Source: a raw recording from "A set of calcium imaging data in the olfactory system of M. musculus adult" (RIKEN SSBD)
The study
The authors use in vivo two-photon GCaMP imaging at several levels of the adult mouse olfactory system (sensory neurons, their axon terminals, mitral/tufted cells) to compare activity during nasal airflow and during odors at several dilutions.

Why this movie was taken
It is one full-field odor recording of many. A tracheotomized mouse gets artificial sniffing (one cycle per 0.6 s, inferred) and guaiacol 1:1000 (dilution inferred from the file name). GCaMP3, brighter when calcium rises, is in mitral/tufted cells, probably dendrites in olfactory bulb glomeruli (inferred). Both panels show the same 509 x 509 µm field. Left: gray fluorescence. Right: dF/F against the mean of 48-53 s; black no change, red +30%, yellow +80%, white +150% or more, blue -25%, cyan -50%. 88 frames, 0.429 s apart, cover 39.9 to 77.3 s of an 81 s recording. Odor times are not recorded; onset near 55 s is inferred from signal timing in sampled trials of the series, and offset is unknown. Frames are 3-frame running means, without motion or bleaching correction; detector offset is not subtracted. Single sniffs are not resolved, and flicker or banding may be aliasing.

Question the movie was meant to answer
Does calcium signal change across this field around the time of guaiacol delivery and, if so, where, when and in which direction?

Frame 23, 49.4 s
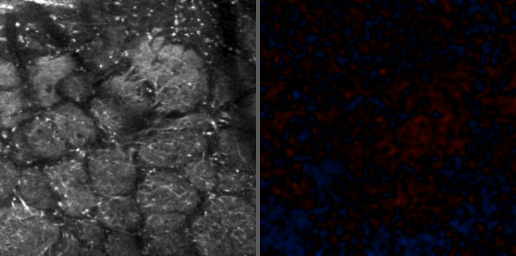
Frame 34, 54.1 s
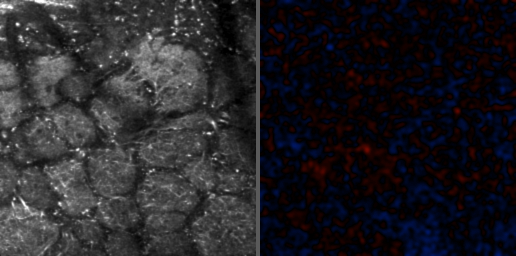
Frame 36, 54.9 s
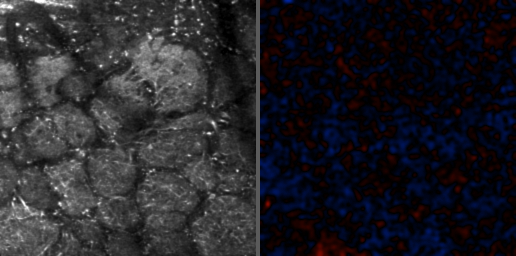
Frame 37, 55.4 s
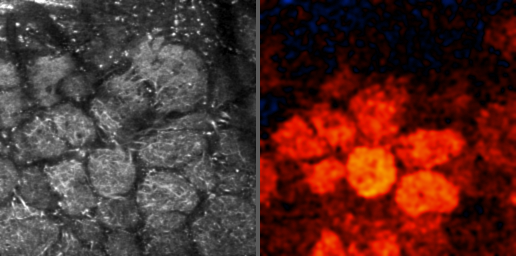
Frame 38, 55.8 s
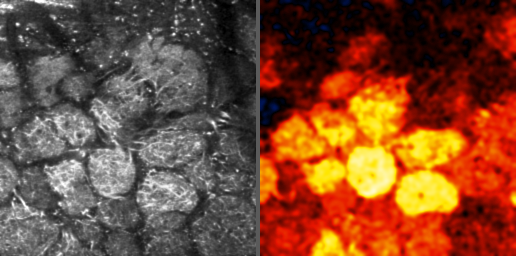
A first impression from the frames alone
A glomerulus with its own late rise and isolated bursts. Seen: it flashes alone before odor (46.3-47.2 s), responds modestly at onset, brightens again near 64.4-65.3 s while neighbours adapt, and flares at about 70.0-70.4 and 73.4-74.3 s after the fast decline, each time filling its own outline. Established: tufted cells within one glomerulus can be coupled electrically and by shared glutamate. Inference: a regenerative whole-tuft burst shared by sister cells, released when local inhibition weakens, explains all-in-one-glomerulus events better than odor concentration does.

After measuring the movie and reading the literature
One glomerulus keeps swelling after its neighbours fall
In one small relay unit of one mouse's smell centre, the output-cell calcium signal climbs slowly during an odor and then keeps swelling and sinking irregularly, in three of three trials but at different moments each time; what drives it is not known.

Two things cannot be tested here: whether sensory axons carry these events, and whether they occur in long odor-free recording. Two results also narrow the first reader's claim. The swells are not a demonstrated rhythm, and they are not wholly isolated.

A glomerulus is a ball of neuropil where axons of one receptor type meet tufts of mitral and tufted cells. One small glomerulus, in one animal, was followed through three guaiacol trials.

What is seen: in the main movie it flashes by up to 19% at 46.3-47.2 s, before odor; 0 of 256 control windows match it. This flash is marginal in Guaiacol_5 (1 of 256 reach it) and not above noise in Guaiacol_6 (10 of 256). At odor onset it rises by 66%, dips to 24%, then passes +100% near 64.8 s, while the oval glomerulus falls by about two fifths. Only 3 of 16 regions rise over that period. After the common fall near 67.5 s it keeps swelling, to +108% and +120%. Five of 16 regions also stay raised then, so staying high is not special.

By one rule there are 12 swells, four in each of three trials, 2.6-6.0 s apart and graded in size. Their times differ between trials, while the oval's ripple repeats (r 0.74-0.94 against -0.14 to 0.10). That argues against fixed sniff aliasing, though T reaches 0.55 when shifted. Forty-seven of 48 small patches move with the rest of the outline.

Could processing make this? The 3-frame mean broadens events and, with detrending, makes random changes look periodic: noise with realistic decay gives similar intervals. It cannot make changes this large in one outline. The excerpt may cut the last swell, and the gray panel is display-scaled and smoothed, so percentages are approximate.

What is untested: the cause. Uniform filling follows from shared input as well as from tuft-made bursts. A neighbour about 95 um away co-varies after odor in 2 of 3 trials but not before it. The nearest paper opened reports spontaneous single-glomerulus transients mostly seen in both glutamate and calcium, and facilitating or slowly returning responses (PMC8059884). Slice work found no fast excitation among external tufted cells (PMC8664379). But output patterns absent from input are known too (PMC8474650). Shared fluctuating drive is most likely (about 65%); regenerative tuft bursts about 18%.

What is left as new is small: trial-jittered swells outlasting the common decline, in one glomerulus of one mouse. The probable source paper could not be opened. Imaging axon and tuft together through minutes without odor would decide.

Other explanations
1) Reader's reading: regenerative burst made in coupled sister tufts, released as inhibition weakens (about 18%). Needs: block of receptors or gap junctions, or axon recording; not possible here, and inhibition was not measured. For: near-uniform signal, trial-jittered timing, rise while most regions fall. Against: graded prominence (0.18-0.78) in 12 of 12 swells rather than a fixed size; swells in a neighbour; slice work found no fast chemical excitation between external tufted cells (PMC8664379), which does not exclude gap junctions or spillover. Uniformity does not separate this from shared input.
2) One or a few cells filling a small glomerulus (about 8%). For: small outline; 1 of 48 patches did not follow. Against: 47 of 48 did. Cell number unresolved.
3) Slow central, modulatory or lateral input shared with the neighbour (about 7%). For: r 0.61 and 0.63 in 2 of 3 trials. Against: 0.18 in the third, none pre-odor.
4) Sniff aliasing, motion, bleaching (about 2%). Needs: fast recording with sniff phase, not available. Indirect test: the oval repeats across trials at zero lag (r 0.94, 0.76, 0.74), T does not (-0.02, 0.10, -0.14). Against this test: T pairs reach 0.55 and 0.41 at shifts of about 1 s, as any irregular slow signal may.

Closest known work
Nearest: PMC8059884, opened. Same: mouse, two-photon, mitral/tufted tufts of single glomeruli; spontaneous transients without odor; facilitating rises; slow return after offset. Differs: short odors; patterns described as consistent across presentations. Left as new: irregular swells, differently timed in each of 3 trials, that continue after the common decline in one glomerulus.
PMC8474650, opened: output glomeruli with on-off responses, slow increases, off-activity; repeated odor, no such swells in passages read.
PMC13116878, opened: ongoing glomerulus-specific calcium fluctuation, similar within a glomerulus; awake, neuronal indicator Twitch-2B; activity reduced by anesthesia.
PMC8664379, opened: slice test of recurrent excitation; mechanism only.
PMC3610170, opened: mitral/tufted glomerular activity in anesthetized mice simple and sniff-predicted; T's swells do not look like that.
PMC6597857, opened: artificial inhalation; sniff-linked activity in clean air.
PMC3459005, opened: model of gap-junction-coupled mitral bursts, about 100 ms scale.
PMC12637039, opened, only a short text available.

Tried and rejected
Rhythm: rejected by surrogates; the 3-frame mean and detrending alone make a spectral peak near 0.15-0.25 Hz. White noise without decay is distinguishable (p 0.003, CV p 0.045), but calcium signals have decay.
Aliasing: not supported by cross-trial comparison. Motion, saturation, repeats: a check.
Oval spill-over: r with T -0.04 to 0.33 in a check, but 0.58 post-odor in Guaiacol_5 in a check, a window that gives -0.09; inconsistent, not fully excluded for that trial.
T correlates with other regions in places: upper left 0.48 and 0.57 pre-odor (Guaiacol_6, _5), bright and left-low 0.47 post-odor in Guaiacol_6.
Inhibition by neighbours: negative correlations during odor (left-low -0.57, -0.12, -0.53; right-big -0.31, -0.49, -0.26; lower-left blob -0.69, 0.45, -0.11) on 20 smoothed frames; not interpreted.
Discarded: 'pre' values in a check's neighbour test and 'sd pre' in a check, contaminated by odor onset.

